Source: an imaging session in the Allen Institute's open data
# A motor cortex neuron that fires after the reward it was meant to earn

For 23 minutes, one neuron in a mouse's motor cortex was in charge of the mouse's water. When the cell brightened, a spout moved toward the mouth. The mouse's success rose from 40% of trials to 73%, which looks like a brain learning to use one of its own cells.

The neuron itself tells a different story. It seldom burst during the seconds in which it could move the spout. Its large bursts came about four seconds after the water, as the mouse finished drinking. The spout crept in on small swells of signal topped by measurement noise, and much of the improvement can be traced to a slow brightening that all the recorded cells shared. Meanwhile the chosen neuron kept its place at the end of an orderly sequence, in which different cells marked the spout's approach, the drink and the end of the drink.

## The circuit and the task

Layer 2/3 of primary motor cortex is a network of mostly excitatory neurons that combines sensory and motor input and passes it to the deeper cells that drive movement. A brain-computer interface tests how flexible this network is. The experimenter picks a "conditioned neuron", makes reward depend on it, and leaves the brain to find a way of driving it.

Other work shows that this can succeed within minutes. In ten mice performing this task, conditioned neurons were chosen for being active yet only weakly responsive to the start of a trial. Their activity roughly doubled within 40 trials while most surrounding cells changed little. Brief bursts produced most of the spout's travel in the last second before reward (Daie and colleagues, 2026, bioRxiv preprint).

This session followed 20 cells, 125 µm below the surface, in a female mouse nearly seven months old. Her excitatory neurons made the calcium indicator GCaMP6s, which brightens when a cell fires, and a two-photon microscope read them about 19 times a second. Each cell's signal includes some background light from the surrounding mesh of axons and dendrites. The experimenter chose the cells, so they are not a random sample. Four minutes of rest came first, followed by 90 complete trials.

Each trial began with the spout withdrawing and a tone. For the next ten seconds, the spout stepped forward whenever the conditioned neuron's brightness exceeded a threshold, and stepped faster the brighter the cell became. Nine steps, about 6 mm, brought it to the point where a lick released water. The mouse scored 49 such hits.

Below, activity is given as a percentage rise above a cell's own slowly changing baseline. A "burst" is a rise of at least 100%. All measurements come from this one session in one mouse.

## The conditioned neuron marks the end of drinking

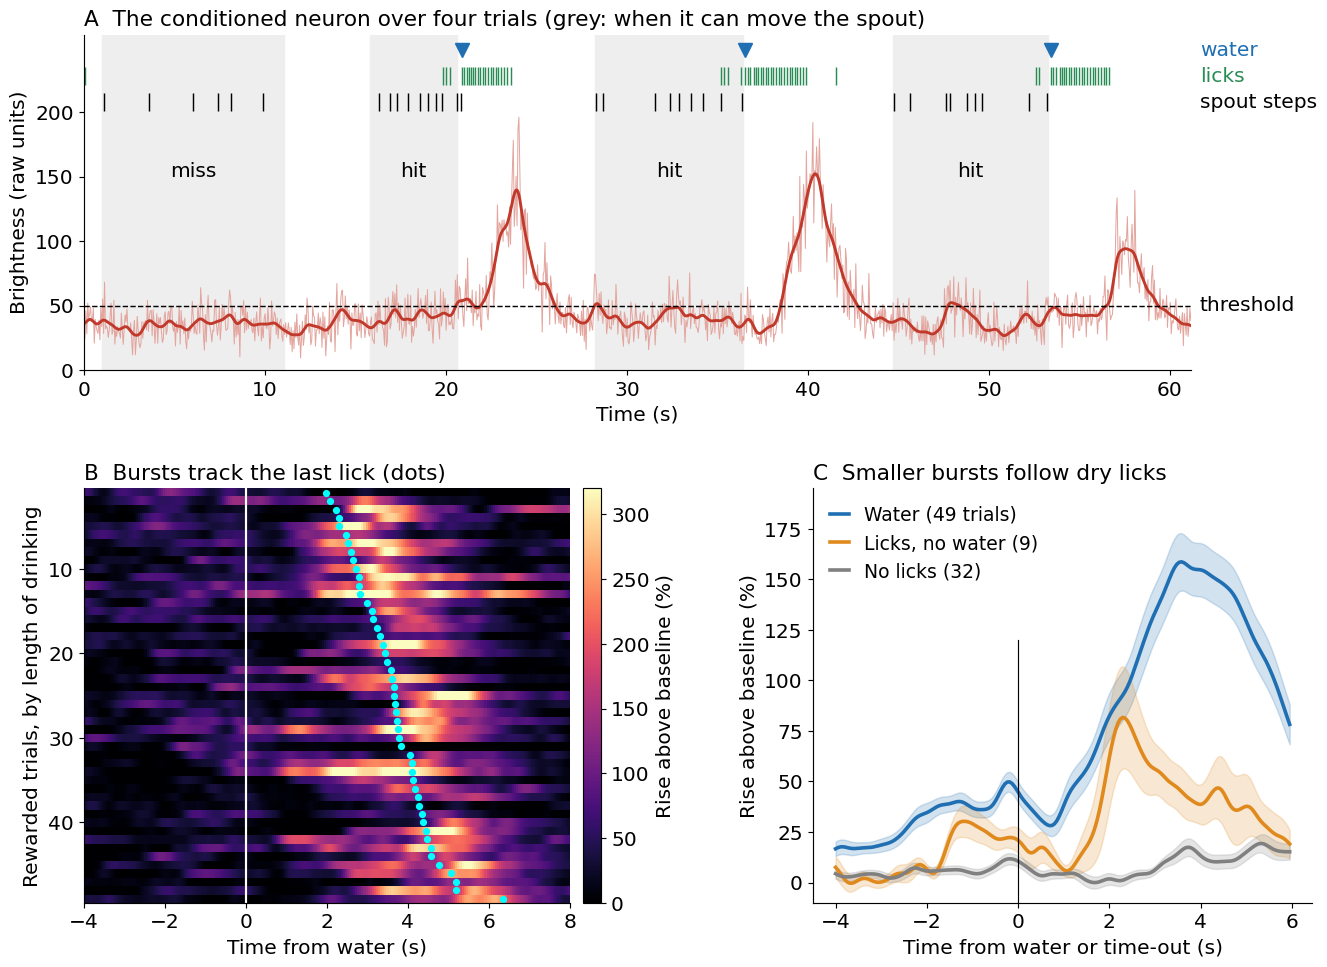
The conditioned neuron burst after 44 of the 49 rewards. Its typical peak on a single trial was 238% above baseline after water, three times the 79% it reached while earning that water. This was a new event, separate from the activity that moved the spout: the signal dipped during the first second of drinking and only then began to climb.

The timing followed the mouse's own behaviour. Drinking lasted between 2.0 and 6.4 seconds, and longer drinks brought later bursts (rank correlation 0.69, unchanged after allowing for time in the session). The burst reached half its height about 0.7 seconds before the last lick and peaked 0.5 seconds after it. Half of all peaks fell between 0.2 and 0.7 seconds after the last lick, a spread three times narrower than their spread relative to water delivery. Longer drinks did not make larger bursts, so the cell was not simply adding up licks.

Water was not strictly required. On nine failed trials the mouse touched the spout with her tongue but got nothing, and five of these ended in a burst. Only one of the 32 failures without a lick did so. The dry bursts came 1.5 to 2.5 seconds after the last contact, later than the rule for drinking predicts. The tongue may have gone on reaching without touching, but only contacts were measured.

Two dull explanations fit poorly. Brain movement, measured about once a second, accounted for only 6% of the variation in the cell's signal. The apparatus also triggered a light pulse of about 2.5 seconds after every trial, starting 2.3 seconds after water and so overlapping most bursts. Most cells dimmed by about 4% during it, but the records do not say whether light reached the brain. The trigger followed lick-free failures too, when the cell stayed quiet, and its ending did not predict the timing of bursts after water. Four of the five dry bursts did peak near its end, so a joint effect of light and licking remains possible.

The burst was already full-sized, at about 350%, after the very first reward, so this session did not teach it, although earlier training might have. Later bursts were if anything smaller, about 200% in the last third of the session. The cell probably belongs to an existing pattern for finishing a drink, such as closing the mouth, swallowing or resettling the body. Signals of this kind are known elsewhere: Purkinje cells in the cerebellum ramp their firing before a bout of licking ends (Gaffield and colleagues, 2022, eLife). That this neuron receives such a signal is a guess.

## The cell is quieter on duty than at rest

The periods in which the neuron controlled the spout made up 52% of the session, yet they held only 4 of its 60 bursts, or 0.3 a minute. At rest, minutes earlier, the same cell had burst 4.8 times a minute.

The rules of the task exaggerate this contrast, because a trial starts only when the cell is dim and ends soon after it brightens. Even so, the resting record cut into mock trials under the same rules still gives about three bursts a minute on duty. Its average activity is then 24% above baseline, against 14% in the real trials. Those mock trials would have been won roughly two times in three, against the 54% the mouse achieved. Four minutes hold too few trials to call that a difference, but there is no sign that the task drew more out of this neuron than idleness did.

The quiet was not confined to the control periods. In the pauses after lick-free failures the cell averaged only 8% above baseline. Over the whole task it averaged 36%, not far below the 43% of rest. Its activity had largely been gathered into the moments when licking ended. Those late bursts even carried a cost, since waiting for the cell to dim typically delayed the next trial by 1.6 seconds.

The cortex as a whole was not subdued, as most of the other cells were more active on duty than at rest. One guess is that this neuron accompanies a movement which an idle mouse makes freely, but which a mouse expecting water makes mainly after licking. Inhibition of the cell between drinks would look the same.

## Small swells and noise move the spout

With bursts so scarce, something else had to supply the steps. The cell's baseline lay at about 32 to 36 brightness units and the threshold at about 50. Individual images scattered around the true level by about 10 units. This flicker was much faster than the indicator and was not shared between cells, as expected from the noise of counting few photons. Single images therefore crossed the threshold regularly, and each crossing could trigger a step.

Of the 661 steps, 73% occurred while the cell's brightness, averaged over the surrounding second, was below threshold. The spout advanced on every failed trial, typically by six of the nine steps required. On hits, only 30% of the steps fell in the final second, unlike the burst-driven rush described in other mice.

Replaying the recorded signal through a model of the spout's rule gives 53% hits, close to the real figure. Replaying it with the flicker averaged over half a second gives 5%.

Noise alone was not enough, however. Simulated flicker on a steady level of 36 units won 7% of trials, whereas on a level of 40 it won more than 70%. The noise turned a threshold that the cell seldom reached into a steep sensitivity to small changes beneath it. Such changes did separate the outcomes: the cell averaged 27% above baseline on hits and 9% on misses. They may reflect a few spikes. They also rose and fell with the other cells (correlation 0.48), so some may be background light.

## Success rises without a larger response

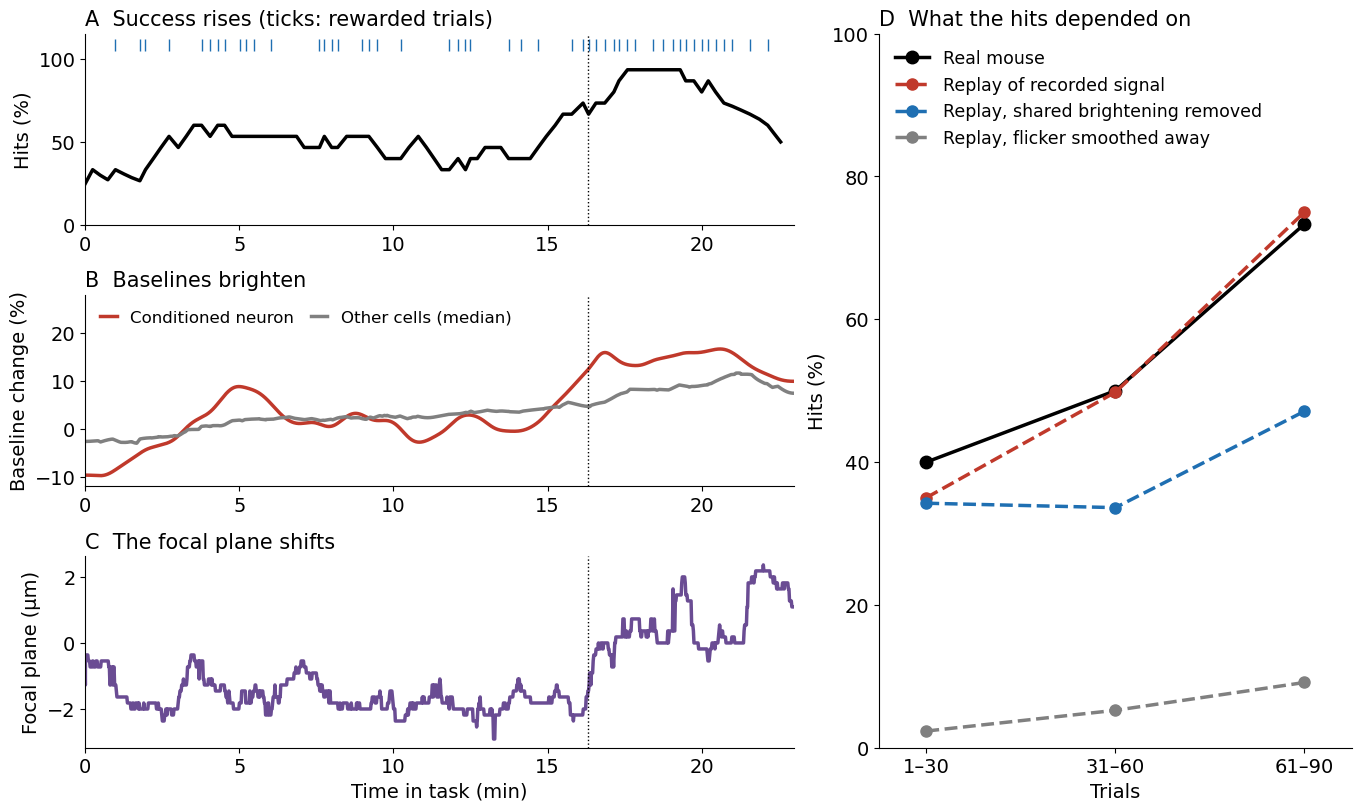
The mouse won 12, 15 and 22 trials in successive blocks of 30, an improvement unlikely to be chance (p = 0.02, first block against last). Most of it came in one late run of 20 hits in 21 trials, after which she missed four of the last six. The conditioned neuron's activity during the control periods showed no matching trend. It averaged 13%, 17% and 13% above baseline in the three blocks.

What changed was the baseline. All 20 cells were brighter in the last block than in the first, the conditioned neuron by 13% and the others typically by 8%. The threshold stayed fixed after the first few trials, so this brightening carried the flicker closer to it. In quiet moments, the share of images above threshold doubled from 4% to 8%.

Replay of the recorded signal yields 35%, 50% and 75% hits across the blocks. With the brightening shared by the other cells taken out, it yields 34%, 34% and 47%. Taking out the conditioned neuron's own baseline change instead gives 34%, 46% and 54%. In these replays, slow brightening accounts for half to two thirds of the gain. The improvement in spout speed that remains is too small to distinguish from chance.

The cause of the brightening is open. About 16 minutes in, the focal plane shifted by roughly 2 µm, and success was 45% before the shift and 80% after it. But the winning streak began two trials earlier, and the cell had been dimmer during rest at a similar focus. A gradual rise in arousal or in background activity could also brighten every cell. A learned increase in steady firing would look like a baseline change too, and cannot be excluded. What the session does not show is the selective growth of trial-related activity reported in other mice.

## Other cells anticipate the spout, and many fall quiet at the drink

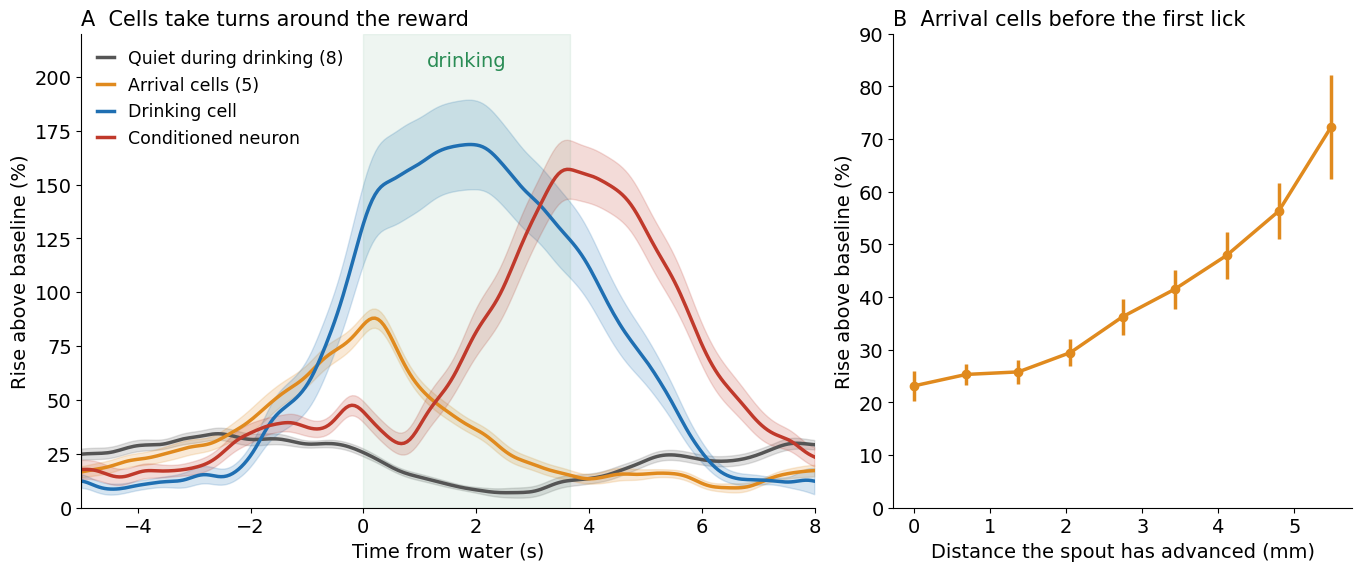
The recorded cells were organised far more around the reward than around the tone. The start of a trial lifted all 20 slightly for about a second, nine of them reliably, but typically by only 6% of baseline, an amount that background light could supply. Five "arrival cells", by contrast, climbed steeply as the spout approached and peaked between 0.6 seconds before and 0.3 seconds after the water.

Before the tongue had touched anything, these cells grew from 23% above baseline with the spout at its start to 72% with the spout one step from its goal. The climb followed the spout's position rather than the time since the tone. Around the first touch they were about equally active whether the trial ended in water (78%) or was one of the nine dry attempts (73%), and they stayed alike over the next two seconds. They probably signal nearness or reaching rather than the reward itself.

Preparing and extending the tongue is one likely source. Touch is another, since in the published task a pole on the spout lets the whiskers sense its approach. The brain moved sideways by about 2.5 µm at the same moment, a sign that the mouse was moving. Discounting everything that tracked this motion reduced the five responses by roughly 30 to 60% but left all five significant.

Once drinking was under way, 15 of the 20 cells were less active than during the approach. Eight dropped reliably below their own session average, falling as a group from 30% above baseline to 8%. This survived allowance for brain motion and for the slight dimming that accompanied the light trigger. After failed trials the same cells fell only from 24% to 18%. A plausible reading is that this patch of cortex is engaged by getting to the water and has less to do once rhythmic licking takes over. Local inhibition and a withdrawal of input would look alike here.

The sequence was stable. A cell's average time course around the first 24 rewards matched its time course around the last 25 with a median correlation of 0.78, compared with 0.33 between different cells. The five arrival cells each scored 0.90 or more, and the conditioned neuron 0.87. The main change in timing followed behaviour: as typical drinks lengthened from 2.8 to 4.3 seconds between the first and last blocks, the conditioned neuron's peak moved from 3.5 to 4.5 seconds after water.

## One cell distinguishes drinks that look the same

A single "drinking cell" began to climb a second or two before the water and stayed active through the drink, but it did so unevenly. On 17 rewards it held a plateau of about 300% above baseline over the first seconds of drinking. On the other 32 it typically averaged about 60% in that period. Eleven of those still had a large peak, most often later in the drink, while on eight it barely responded. The mouse licked at the same pace in both cases, about 14 times in the first two seconds, and drank for about as long, 3.5 against 3.7 seconds.

The brain's movement did differ. During the strong responses it was displaced in depth by 2.1 µm, compared with 0.5 µm on the other drinks, although the two sets overlapped. Displacement probably did not create the signal, because similar displacements away from licking left the cell only 15% above baseline. The cell also gave 11 of its 59 bursts more than two seconds from any contact with the spout.

A reasonable guess is that the mouse drank in more than one posture, perhaps sometimes bracing a limb or straining forward, and that this neuron belongs to one of them. If so, what looks like an unreliable reward response is a reliable response to a movement that was not measured.

## Partners at rest say little about partners in the task

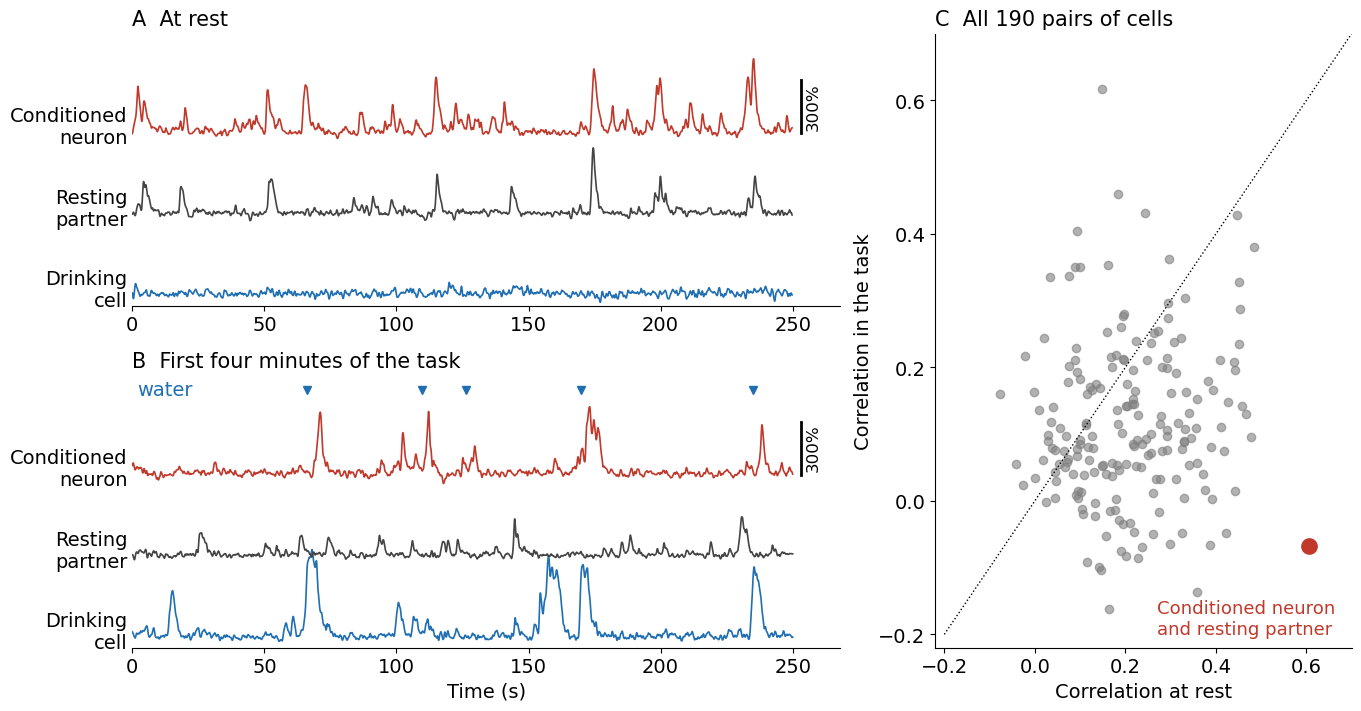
At rest the cells' signals tended to rise together, with an average correlation between pairs of 0.21. Much of this may be background light, because cells that never burst at rest were just as correlated. In the task the average fell to 0.11. The shared fluctuation stayed the same size, but most cells added more activity of their own.

The pairings also changed. Across all 190 pairs, the strength of a partnership at rest said almost nothing about its strength in the task (correlation 0.06, within chance). Short recordings explain only part of the mismatch. The two halves of the rest period resembled each other at 0.44. Four-minute stretches of the task resembled one another at 0.34 to 0.70, but resembled rest at no more than 0.12.

The conditioned neuron is the clearest case. At rest it formed the tightest pair in the sample with one other cell, at a correlation of 0.61, built on a handful of shared bursts too large to be background. In the task their correlation was −0.07. The separation was already complete in the first four minutes, when both cells were still active, so it did not develop through this session's training. The drinking cell changed in the opposite way, from silence at rest to some of the largest signals of the session.

Some resting structure did survive. Away from licking, the task's pairings resembled those at rest weakly but detectably (0.22). The simplest account is that correlations here reflect shared input on top of shared background. At rest, a common drive such as fidgeting or arousal may recruit several cells at once. In the task, approach, drinking and stopping recruit them at different moments. No change in the connections between the cells is needed.

## What this session suggests

Many of these cells had well-defined places in the act of getting a drink, and 23 minutes of conditioning left those places largely as they were. The conditioned neuron could produce a large burst, and did so after nine rewards in ten, but that burst never moved ahead of the water.

Two features may have held it there, though one session cannot test either. In the task the cell's usual occasion to fire came at the end of licking, so the most obvious way to activate it was available only once the spout had arrived. And because noise advanced the spout on every trial, the mouse probably received poor information about which of her own actions had helped. She collected more water as the session went on, with little sign that she had gained control of the neuron.

